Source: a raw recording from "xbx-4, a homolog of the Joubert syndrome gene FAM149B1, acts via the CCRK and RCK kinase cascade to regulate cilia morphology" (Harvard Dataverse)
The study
XBX-4 is the worm homolog of the Joubert syndrome protein FAM149B1. The collection holds GFP time-lapses of XBX-4 in amphid, AWA and phasmid sensory cilia, in wild type and in mutants of dyf-18 (the worm CCRK kinase), with kymographs and particle velocities.

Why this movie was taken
It is one of several wild-type phasmid recordings made to look for XBX-4 movement in cilia. All recordings were deposited, including ones filed as not moving or discarded, so movement should not be assumed. It shows the tail of a live wild-type worm; phasmid neurons are tail sensory neurons. Grey is XBX-4::GFP (488 nm), with promoter (xbx-4) and tag order inferred from the file name. Dendrites and tissue autofluorescence may also appear. Single plane, 206 frames, 0.301 s apart, 0 to 61.7 s; 512 x 512 px, 0.133 µm per pixel (about 68 µm across). No stimulus is recorded; age, immobilisation and body orientation are unknown. Lightly smoothed, fixed contrast with gamma 0.51, so the brightest spots may clip; no bleach correction. The stack was probably motion-aligned before deposit: shifting black borders and whole-image jumps or rotations can be artefacts.

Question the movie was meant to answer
Where is XBX-4::GFP in wild-type phasmid cilia, and does any of it move along them; if so, in which direction and how fast?

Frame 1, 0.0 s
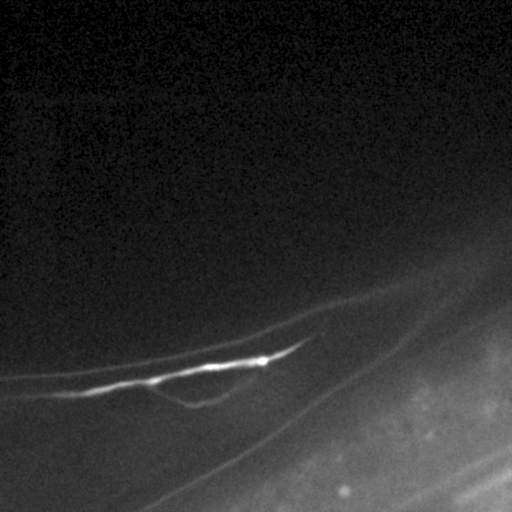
The phasmid neurons PHA and PHB are chemosensory cells in the worm's tail; each sends out a dendrite ending in a cilium about 8 µm long [PMC11043347], housed in a channel formed by sheath and socket glia. In other work on worm cilia, kinesin-II and OSM-3 carry IFT trains toward the tip, at about 0.75 µm/s in the middle segment and 1.2 to 1.3 µm/s in the distal one [PMC3112216], and dynein returns them. XBX-4's human homolog FAM149B1 is a Joubert syndrome protein, and CCRK-family kinases such as DYF-18 help control ciliary length and IFT. The experiment asks whether XBX-4 travels along the cilium, as IFT cargo would, or stays put.

At the start, XBX-4::GFP fills a thin process for about 40 µm, far longer than a phasmid cilium, so most of it is probably dendrite. The two tail outlines converge toward the tail tip, which gives the orientation: the brightest swelling is probably the ciliary base, and the smooth taper beyond it, about 8 µm long and pointing toward the tail tip and body surface, is the cilium or the overlapping PHA and PHB cilia. The opposite, fading end is dendrite running toward the cell bodies. A much fainter process curves away from a swelling well up the dendrite, perhaps the partner neuron's dendrite. The brighter granular tissue lies outside the tail outline, so it belongs to another animal or another stretch of body. Continuous signal could hide moving particles; one frame cannot reveal transport.

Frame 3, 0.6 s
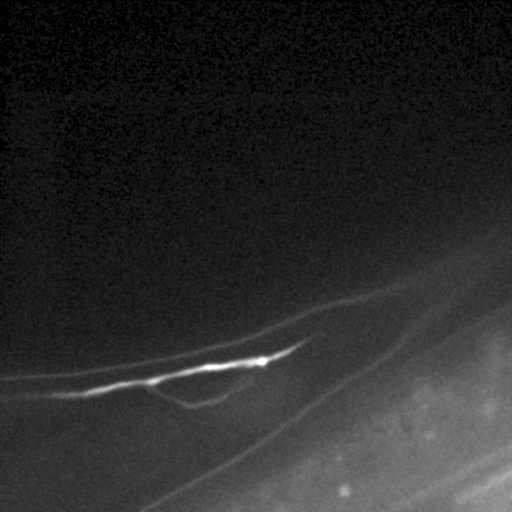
Over this 0.6 s the phasmid neurons show no resolvable redistribution of XBX-4::GFP: the bright swellings keep their places and relative strengths, and the tapering ends look the same apart from flicker. At the IFT speeds known from other work, a particle would advance only about 0.4 µm in the middle segment and somewhat more distally, so the interval is too short to exclude transport. It does suggest that the swellings, at the probable ciliary base and along the dendrite, are standing accumulations or thicker stretches rather than fast-moving trains themselves. Small particles could still pass unseen within that bright, continuous signal.

The fainter side process does not only leave one swelling; it also arcs back toward the brightest swelling, dimming before any clear junction. It could be the partner dendrite running briefly apart from the main one and rejoining it near the ciliary base.

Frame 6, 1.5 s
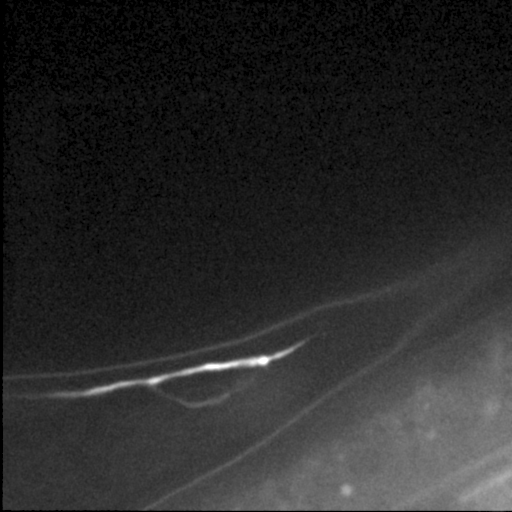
XBX-4::GFP still shows no resolvable transport in the phasmid process: the swellings keep their spacing, relative brightness and distance from the faint side process. The whole field shifts by about 0.2 µm, but the autofluorescent granules and body outline shift with the neuron, so this is worm movement or frame alignment rather than protein travelling along the process.

The stillness is now more informative. Over the 1.5 s since the start, a train at the middle-segment speed known from other work would cover about 1 µm, enough to change the spacing between swellings. The swellings therefore are not single IFT trains moving steadily at that speed. They more likely hold XBX-4 that is tethered or confined where the process widens or neurites overlap, although molecules could still exchange within a pool of constant brightness. Weaker particles, especially in the tapering cilium beyond the brightest swelling, remain untested.

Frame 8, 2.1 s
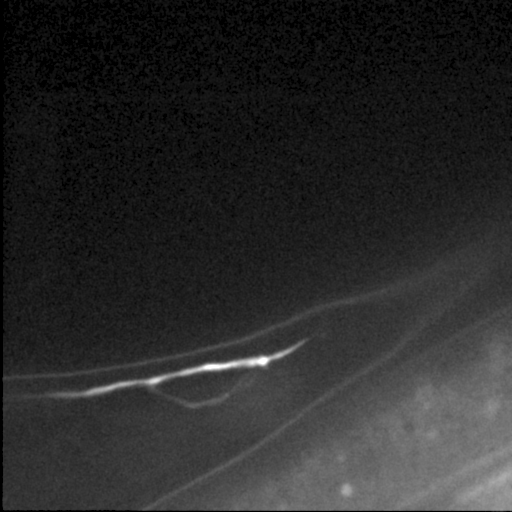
XBX-4::GFP in the phasmid processes shows no resolvable redistribution over these 0.6 s. The swellings, the faint side process and both dim ends keep their arrangement, and the small brightness differences do not progress along the process from frame to frame. A particle moving at the middle-segment IFT speed known from other work would now have covered about 1.5 µm since the start, so the case that the bright swellings are not travelling trains is a little stronger.

The earlier note leaned too far toward tethering. Freely diffusing XBX-4 could give the same stable pattern, because a wider or overlapping stretch of neurite holds more protein in the focal plane while molecules keep exchanging. Steady brightness cannot separate bound from mobile protein; photobleaching one swelling and watching it recover could. Weak trains could still be passing beneath this pool.

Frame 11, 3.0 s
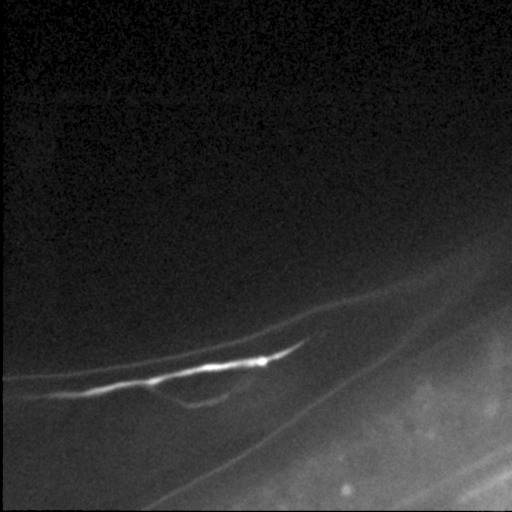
XBX-4::GFP again shows no resolvable directional transport in the phasmid process. The main swellings keep their spacing and relative brightness, although a train at the middle-segment IFT speed known from other work would have covered about 2 µm since the start. That argues only about the bright swellings. In the cilium the signal flickers too much for three seconds of recording to reveal or exclude particles.

The faint side process keeps its place, with its bend steady relative to the main process. Its limb nearest the junction dims briefly, but no discrete particle travels along it and the bend and returning arc keep their brightness. Noise or a small depth change in that thin stretch probably explains this better than XBX-4 redistribution. The dendrite's dim end, away from the tail tip, may likewise be where the neurite leaves the focal plane, not where the protein stops.

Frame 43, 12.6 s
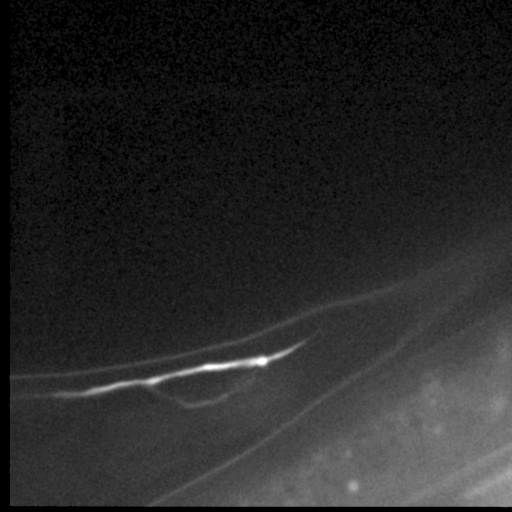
The phasmid cilium now shows XBX-4 on the move. In the taper beyond the brightest swelling, faint pulses of XBX-4::GFP travel toward the ciliary tip at about 0.9 to 1 µm/s; the clearest covers about 4 µm between roughly 7 and 11 s. They are hard to follow by eye in single frames. The speed lies between the middle- and distal-segment rates of kinesin-driven trains in other work (about 0.75 and 1.2 to 1.3 µm/s) [PMC3112216], so XBX-4 probably rides anterograde IFT, though no motor or train is labelled here. No returning movement is resolved.

The dendrite behaves differently: its swellings keep their spacing after 9.6 s, with no consistent movement either way. Much of the protein there is therefore a standing pool, with the ciliary base as the likely loading site.

The granules now lie about 1 µm further from the brightest swelling. Because they sit outside the tail outline, this is the tail sliding past a neighbouring body, not tissue moving inside it; my earlier note that they shift together no longer holds over this longer interval. The slide is about ten times slower than the ciliary pulses and cannot produce them. The side process keeps its place and brightness, apart from a slight fading of the limb nearest the junction.

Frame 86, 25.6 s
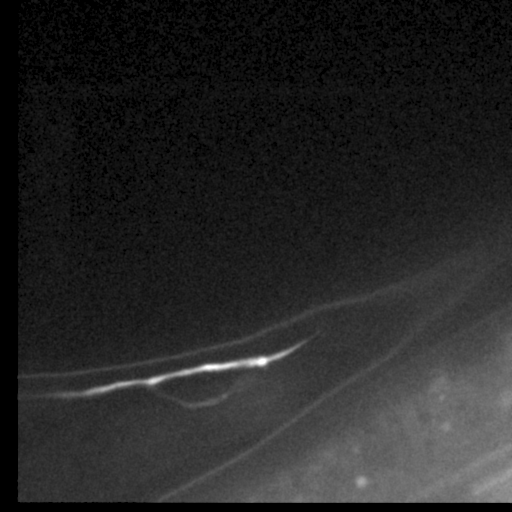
The phasmid cilium keeps sending XBX-4 toward its tip. Further faint pulses leave the region of the ciliary base and move outward, for example between about 19 and 21.5 s at roughly 1 µm/s and, nearer the tip, between about 20 and 25 s at roughly 0.7 µm/s. Repeated departures look like continuing traffic rather than a single event, as expected of IFT cargo. No baseward movement stands out. In other work retrograde trains run at roughly 1.1 to 1.7 µm/s [PMC3112216, PMC5331336], so weak returning cargo could still be missed.

The dendritic swellings stay in place 13 s later, with the same spacing. The brightest swelling and the cilium have dimmed by about a tenth since the start, while the dendrite between the swellings has not. Bleaching is one likely cause, with resupply from the cell body or a depth difference perhaps sparing the dendrite.

The neighbouring granules slide about 1.2 µm relative to the tail. They barely change position relative to the image border, so the alignment followed the neurites and the tail did the moving. The side process moves with the main process, as expected if it lies in the same tail.

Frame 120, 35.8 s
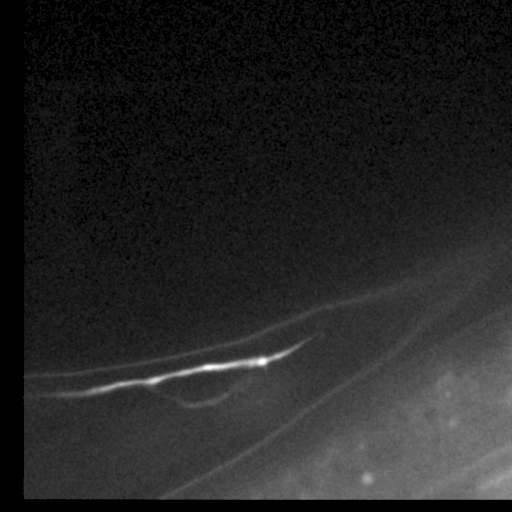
XBX-4 transport in the phasmid cilium is harder to make out over these 10 s. One pulse that entered earlier finishes its run near the tip by about 29 s, at roughly 0.6 µm/s. After that the movement still favours the tip, but weakly, and no single pulse stands out clearly. Fewer labelled trains, or the same traffic seen with less signal, would look alike.

The ciliary base and nearby cilium continue to dim, the base to about four fifths of its starting signal, while the dendrite between the swellings stays level. The autofluorescent body alongside dims by a similar amount, so bleaching explains most of it without any loss of XBX-4. The dendritic swellings keep their spacing, and the limb of the side process nearest the junction fades slowly.

The tail slides about 0.9 µm further past the neighbouring granules, near 0.1 µm/s, similar to the previous interval. That steadiness favours slow creep, perhaps relaxation or drift of a restrained worm, over a discrete muscle contraction. The granules again stay fixed relative to the image border, so in the raw recording the tail did the moving.

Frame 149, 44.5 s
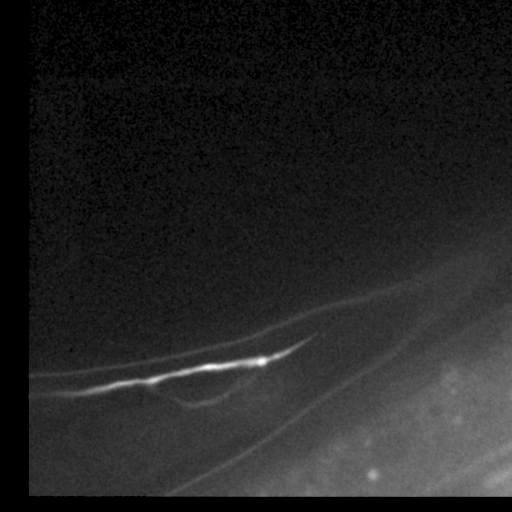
The phasmid cilium again shows clear outward traffic of XBX-4. A pulse leaves the stretch just beyond the ciliary base at about 41 s and moves some 3 µm toward the tip by 44 s, at about 0.9 to 1 µm/s, and the interval as a whole favours the tipward direction at that speed. This matches the earlier pulses, so the quieter stretch before it was not the end of transport. No returning particles are resolved.

The dendritic swellings keep their spacing for another 8.7 s with nothing advancing between them, so the dendrite still looks like a standing pool. The swelling at the side-process junction dims by about a tenth, and the ciliary base to about three quarters of its starting signal. The returning arc of the side process keeps its brightness, and no XBX-4 is seen entering it.

The slow displacement also continues: the tail slides about 0.8 µm further past the neighbouring granules, still near 0.1 µm/s, which fits passive creep better than a contraction.

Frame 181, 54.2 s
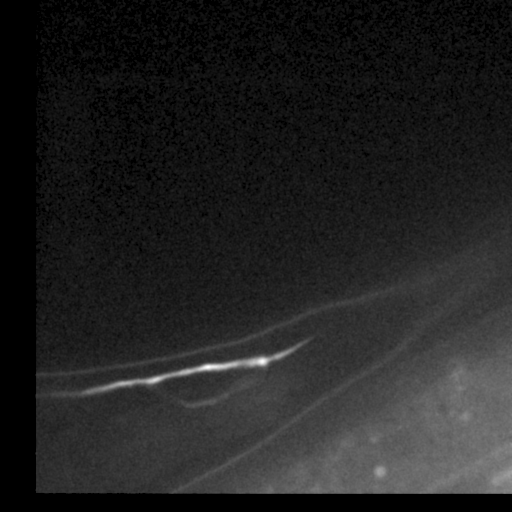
The phasmid cilium carries XBX-4 outward in some of the clearest runs so far: one pulse travels about 4 µm between roughly 46.5 and 51 s, and signal farther out moves between about 48 and 52 s, both near 0.85 µm/s. The direction is again toward the tip, and no baseward run stands out. The steady speed over successive runs supports motor-driven transport over diffusion, which would spread signal both ways.

The dendrite keeps its swellings in place over another 9.7 s, without consistent movement in either direction. Local retention or balanced exchange would both look like this. The ciliary base has fallen to about two thirds of its starting signal, much like the neighbouring autofluorescence, while the dendrite between the swellings has hardly dimmed.

The side process's limb nearest the junction is now about half as bright as at the start, whereas its bend has lost about a quarter, with no signal travelling between them. The fading has been gradual, so bleaching plus a slow depth change is likely. The continuity of the loop depends on such faint stretches and does not prove a rejoining neurite.

The tail slides about 1 µm further past the granules, again near 0.1 µm/s, which still suggests slow creep of a restrained worm.

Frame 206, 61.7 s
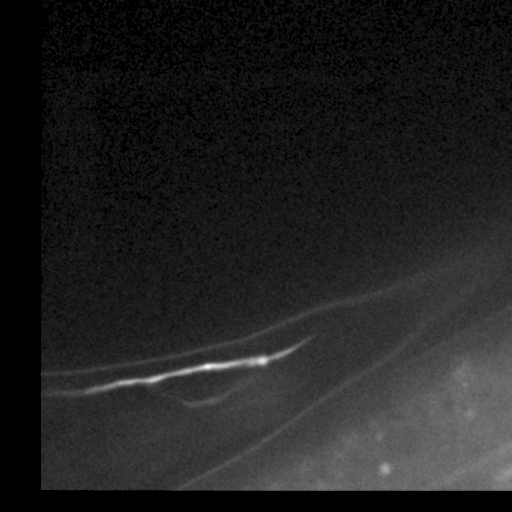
The phasmid cilium ends the recording with a weaker but still tipward-biased flow of XBX-4, at about 0.9 µm/s and only just above the noise, while the dendritic swellings have not moved. Over the minute, then, XBX-4 has two visible states: a stationary distribution along the dendrite and at the ciliary base, and small outward-moving pulses in the cilium. Baseward return is not resolved. Cargo that turns round at the tip could come back as small or rapid particles, or by diffusion.

The swellings keep their spacing, but their ranking changes: the ciliary base, brightest at the start, has dimmed to about 60% and now peaks slightly below the neighbouring dendritic swelling. The cilium near the base has dimmed by about a third, as has the autofluorescent neighbour, so bleaching is the simplest cause. The dendrite between the swellings has lost almost nothing, perhaps because unbleached protein resupplies it or because it has come better into focus.

The side process's limb nearest the junction remains faint, with no signal travelling into it. The tail slides about 0.8 µm further past the neighbouring granules, still near 0.1 µm/s. The dendrite's far end reaches the image border, so it probably continues beyond the field toward the cell bodies.

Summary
The phasmid neurons PHA and PHB sense chemicals through cilia at the ends of their dendrites. In other work, kinesins drive IFT trains toward the ciliary tip and dynein returns them. Here XBX-4::GFP fills a process visible for about 40 µm. Most of it is probably dendrite, perhaps two overlapping neurites; the last 8 µm or so, tapering toward the tail tip beyond the brightest swelling, is the likely cilium, and that swelling the ciliary base. The dendritic swellings stay in place from 0 to 61.7 s. In the cilium, faint pulses of XBX-4 run toward the tip at about 0.9 µm/s, clearest at about 7 to 11, 19 to 25, 41 to 44 and 46.5 to 52 s. Base and nearby cilium dim by 35 to 40%, much like the neighbouring autofluorescence, so bleaching is the simplest cause; the dendrite between the swellings hardly dims. Meanwhile the tail slides about 6 µm past a granule-filled body lying outside its outline, at a nearly steady 0.1 µm/s.

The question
XBX-4::GFP lies in the dendrite, in fixed swellings, at the probable ciliary base and along the cilium. Some of it moves: small pulses travel from near the base toward the tip at about 0.9 to 1 µm/s, with individual runs from about 0.6 to 1.1 µm/s. This is between or close to the middle- and distal-segment rates of anterograde IFT in other work (about 0.75 and 1.2 to 1.3 µm/s) [PMC3112216], so XBX-4 probably travels with IFT trains, though no motor or train is labelled. Baseward movement is not resolved, and no directed movement is found in the dendrite. The pulses are weak, about a tenth of the local signal, and are seen by following the cilium over time rather than in single frames; the supplied kymograph misses them because its line crosses the dendrite. Transport is harder to see at about 29 to 40 s and after 54 s. Another wild-type phasmid recording shows similar outward movement.

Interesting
1. XBX-4 moves in the cilium but stands still in the dendrite. I am confident of the tipward direction, fairly sure of the speed, and unsure what carries it. Two-colour imaging with an IFT-B protein or OSM-3, and kinesin-II or osm-3 mutants, would test whether it rides trains and on which motor.

2. Outward traffic is visible but return is not. XBX-4 may leave the trains at the tip and diffuse back, or return in particles too small or fast for this recording. Faster imaging and photobleaching of the tip would decide.

3. A faint side process leaves one dendritic swelling and arcs back toward the ciliary base, about 14 µm away. It may be the partner neuron's dendrite running apart briefly, or a branch. The loop shape is clear, its rejoining is not. Z-stacks with PHA- and PHB-specific labels would decide.

4. The ciliary base dims more than the dendrite between the swellings. Bleaching, resupply of the dendrite from the cell body and slow focus change could combine. A co-expressed cytoplasmic red fill and photobleaching of one compartment would separate them.

